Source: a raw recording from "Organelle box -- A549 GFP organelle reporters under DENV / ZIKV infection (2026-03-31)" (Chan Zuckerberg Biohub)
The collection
Live human A549 lung adenocarcinoma cells, each well carrying one GFP-tagged organelle marker, were imaged in 3D every 6 h on a spinning-disk confocal, in two uninfected wells, with dengue virus or with Zika virus. The collection allows organelles to be compared over time with and without infection. For this marker, the record lists uninfected fields (wells A4, B4) and dengue fields (well C4).

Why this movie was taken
It is one uninfected control field, from well A4; nobody chose it for what it shows, and it may be uneventful. Left, grey: GFP-tagged PEX3, a peroxisome marker, as a maximum projection that may not span the whole cell depth, shown with gamma 0.7 and fixed contrast; the brightest parts can saturate. Right, grey: label-free phase of the same field, one plane, reconstructed from brightfield. There is no nuclear, membrane or infection channel. Scale 0.352 µm per pixel, so each panel is about 210 µm wide. There are only 4 frames, at 0, 6, 12 and 18 h after the first; cells can move, divide or detach unseen between them. Bleaching, drift and focus are not corrected. Fields of one well may overlap and are not independent replicates.

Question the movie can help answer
In uninfected cells, do the distribution and brightness of the PEX3 signal, and the number, shape and arrangement of the cells, change or stay the same over 18 h?

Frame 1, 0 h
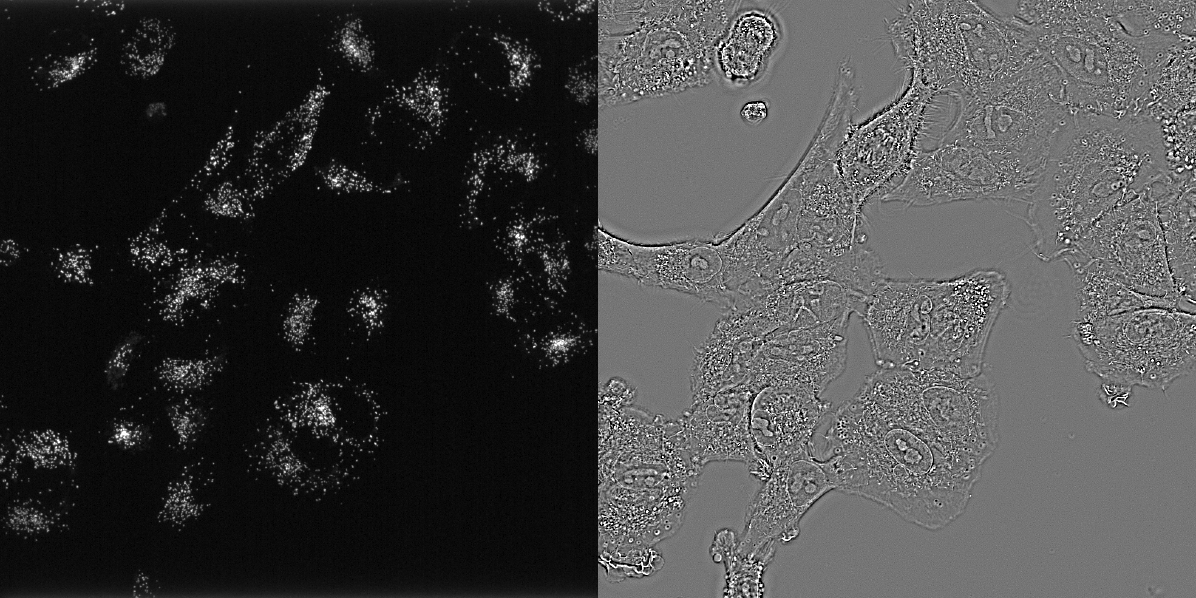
These A549 lung epithelial cells carry GFP on PEX3, a peroxisomal membrane protein that docks PEX19 as it delivers other membrane proteins, so each punctum reports one peroxisome or a tight cluster. Peroxisomes shorten very-long-chain fatty acids, help make ether lipids, handle hydrogen peroxide and carry some MAVS for antiviral signalling. They travel on microtubules and are renewed by growth, fission and pexophagy. In other work, dengue, Zika and West Nile infection reduce peroxisome number; capsid binding of PEX19 was proposed as the cause, but Zika capsid lowers peroxisome abundance largely without that binding (PMC8874546). This uninfected field provides a baseline for how much the population changes without virus.

At the start, the cells look mostly healthy and subconfluent: flat, with clear nuclei and nucleoli, joined in islands with free edges facing bare substrate. Most contain many separate puncta, concentrated around the nucleus and sparser toward the thin margins, with dark hollows where nuclei exclude them. Packing varies, from tight juxtanuclear clusters to wide scatter, and an elongated cell carries peroxisomes far along its narrow extension. A few cells also show weak diffuse haze, possibly tagged protein outside peroxisomes or out-of-focus light. One rounded, refractile cell near the upper island keeps dispersed, rather dim puncta and is drawn in at the waist; it may be dividing or losing adhesion, which one frame cannot settle.

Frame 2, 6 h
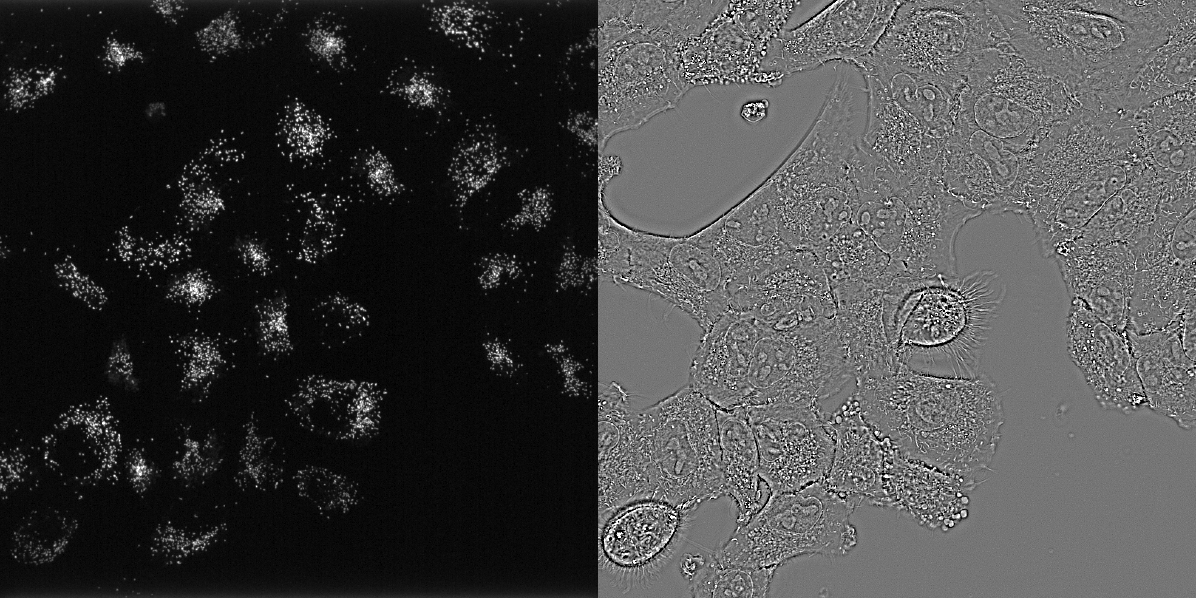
The epithelial sheet keeps growing and rearranging while its peroxisome population stays recognisably the same. Bare substrate falls from about 35% to 24% of the field as cells close up many gaps inside the central island and occupy part of the bay below the upper island, probably through spreading, migration and division together. Two rounded, refractile cells, one on the central island's free edge and one at the lower left, carry fine radial retraction fibres, which favours mitotic rounding; chromosomes cannot be confirmed. Their peroxisomes form a loose, uneven shell around a darker interior, with few puncta of ordinary brightness in the central cell and dimmer ones in the other. In dividing HEK293 and HeLa cells, peroxisomes instead gather around the spindle poles (PMC2633614), and no such two-pole grouping is evident here. Rounding up may also carry some puncta out of the imaged depth, so this need not be real loss.

The earlier rounded cell is gone, and granular, flattened cells occupy its area. Division and respreading would explain this, but the 6 h gap hides the lineage. A pair of granular cells with knobbly margins beside the large lower cell may also be recent daughters.

Elsewhere PEX3 remains punctate at broadly similar brightness, and puncta keep pace with the ground the cells cover, so turnover appears roughly balanced.

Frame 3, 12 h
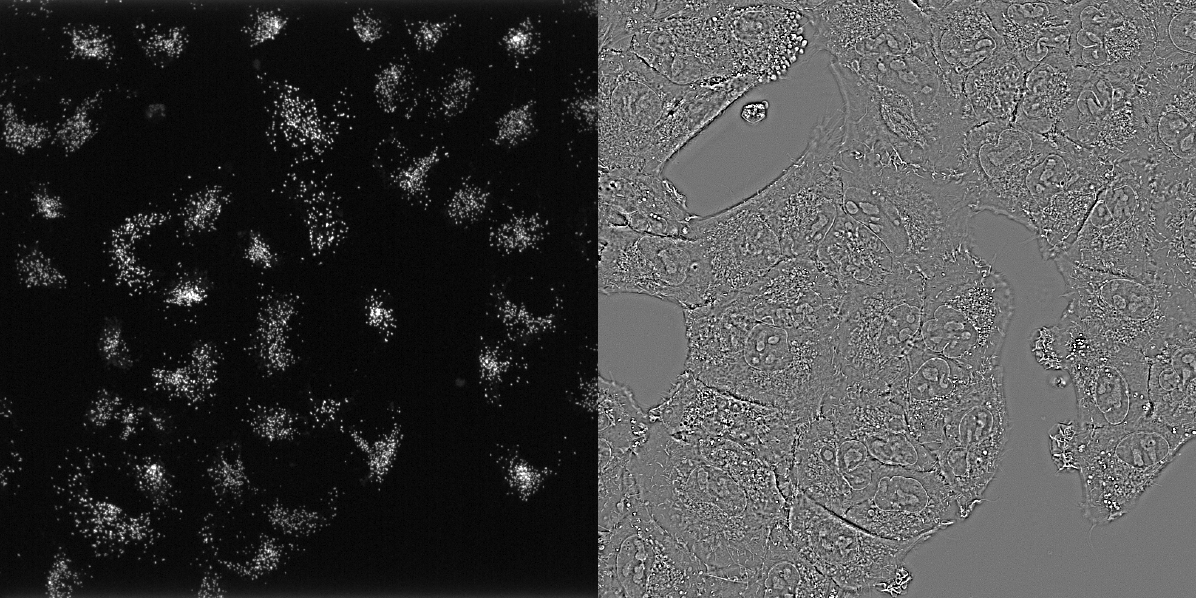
The sheet keeps filling in, and the cells that had rounded up are back in flat epithelium. Both cells with retraction fibres are gone, and spread cells with clear nuclei and nucleoli occupy their places, which supports completed mitosis over death, though neither division was caught. The knobbly, granular pair has likewise given way to smooth, flattened cells, consistent with daughters respreading. The upper gap shrinks from about 2,100 to 1,200 µm², mainly because cells on its left side advance roughly 25 µm; the smooth concave edge facing them gains no ground. The right island has spread about 30 µm into bare substrate alongside the central one, narrowing the bay, and the upper right is more densely packed with separate peroxisome groups, probably through division plus migration into view.

PEX3 remains punctate at similar brightness. Along the central free edge, one cell has a compact cluster while others have scattered or branching arrays, so clustering probably follows cell shape and microtubule layout. Blebby clumps on the right island's edge have little or no PEX3 signal; they may be shed fragments or dying cells.

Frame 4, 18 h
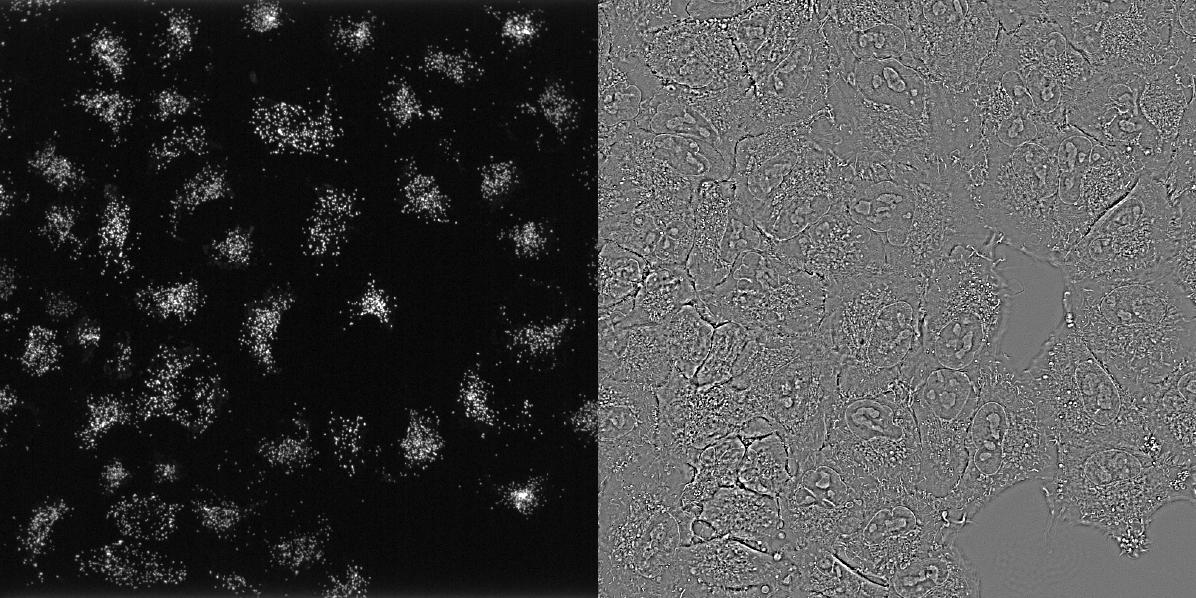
The epithelium is now nearly confluent, with only about 5% of the field bare: cells have closed both the upper gap and the left-hand bay, and have narrowed the channel to the right island to a small hole plus bare substrate at the lower right. Spreading and migration from both sides probably did much of this, with division adding cells. Where the left bay was, and further down the left side, small cells now sit tightly packed with sharp borders. Two small neighbours at the lower left carry only about 24 and 14 puncta, each of ordinary brightness. They may be sisters sharing one mother's peroxisomes, though the shares would be unequal, and crowding could also explain their size. Small cells in the old bay likewise hold few puncta, some over a diffuse haze.

PEX3 remains punctate and similarly bright, so the added cells keep peroxisome populations, probably by growth and fission. Large spread cells still scatter their puncta, while a cell at the old central free edge keeps its compact cluster. The round body in the upper gap, with only faint diffuse PEX3, has gone, probably detached debris or a dying cell. Over 18 h, puncta in the field rise by nearly half, in step with the area cells cover, so this uninfected field gains cells and cover with no evident peroxisome loss.

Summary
A549 cells carry GFP-PEX3 on peroxisomes, the organelles that handle very-long-chain fatty acids, ether lipids and peroxide. Cells move these organelles along microtubules and maintain them by growth, fission and pexophagy. At 0 h the cells form subconfluent islands with free edges, and most keep many puncta around the nucleus. By 6 h the central island has closed internal gaps, and two rounded cells with retraction fibres, probably in mitosis, hold few or dim puncta in a loose peripheral shell. By 12 h flat cells occupy both places and the sheet is denser. By 18 h the upper gap and left bay are closed, leaving only a small hole and bare substrate at the lower right. Small, tightly bordered cells with few puncta now pack parts of the left side. Spreading, migration and division probably all contribute, but the 6 h gaps hide individual events. Peroxisomes stay punctate throughout and their number rises in step with cover, so renewal probably keeps pace with growth.

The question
The movie answers this partly. Cell cover rises from about 65% to 95% of the field, and separate peroxisome groups, a rough proxy for cells, rise from about 37 to 50. Cells change from elongated or widely spread at free edges to more closely packed. PEX3 keeps its punctate, mostly juxtanuclear pattern, with both compact and scattered arrays always present. Detected puncta rise by about 47%, from roughly 2,200 to 3,300, yet stay at 72–78 per 1,000 µm² of covered area, and their median brightness shifts only slightly upward. A second field of the same well and one from the other uninfected well likewise gain cover at nearly constant puncta density. Peroxisomes per cell remain only approximate, because cells were not segmented, crowded puncta merge and the projection may miss depth. Bleaching, focus and saturation could hide modest brightness changes. Three fields cannot represent all uninfected cells.

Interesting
1. Both rounded cells at 6 h carry fewer or dimmer puncta than most flat cells, in an uneven peripheral shell. A pair of rounded cells joined by a thin bridge in another field of this well is also dim and dispersed, which links the pattern to division. In HEK293 and HeLa cells, mitotic peroxisomes gather at spindle poles (PMC2633614); A549 may differ, or the stage or depth may hide it. Confidence is moderate for the pattern, low for its cause. Imaging every few minutes with chromosome and spindle dyes and full z-stacks would show positions and count the daughters' shares.

2. A cell left of the central island's middle shows diffuse PEX3 haze around its puncta at 0 h, a similar one lies nearby at 6 and 12 h, and small hazy cells sit there at 18 h. PEX3-GFP reaches mitochondria in cells expressing it highly (PMC4172262), but the total signal of the hazy cells measured at 12 and 18 h is not high, and defocus or autofluorescence is possible. Confidence is low. Co-staining PEX14, ER and mitochondria, with untagged controls, would test this.

3. A smooth, concave edge borders the upper gap, but it advances only about 5 µm by 6 h and no further by 12 h, while the left margin advances about 33 µm. Cells therefore close most of the gap from the other side, probably by spreading and crawling. In other epithelia, concave edges favour actomyosin purse strings (PMC12527913); here such a cable may hold the edge taut rather than close it. Confidence is moderate for the one-sided closure, low for the cable. Actin and myosin imaging, laser cutting of the edge, and separate inhibition of myosin II and Arp2/3 could test this.

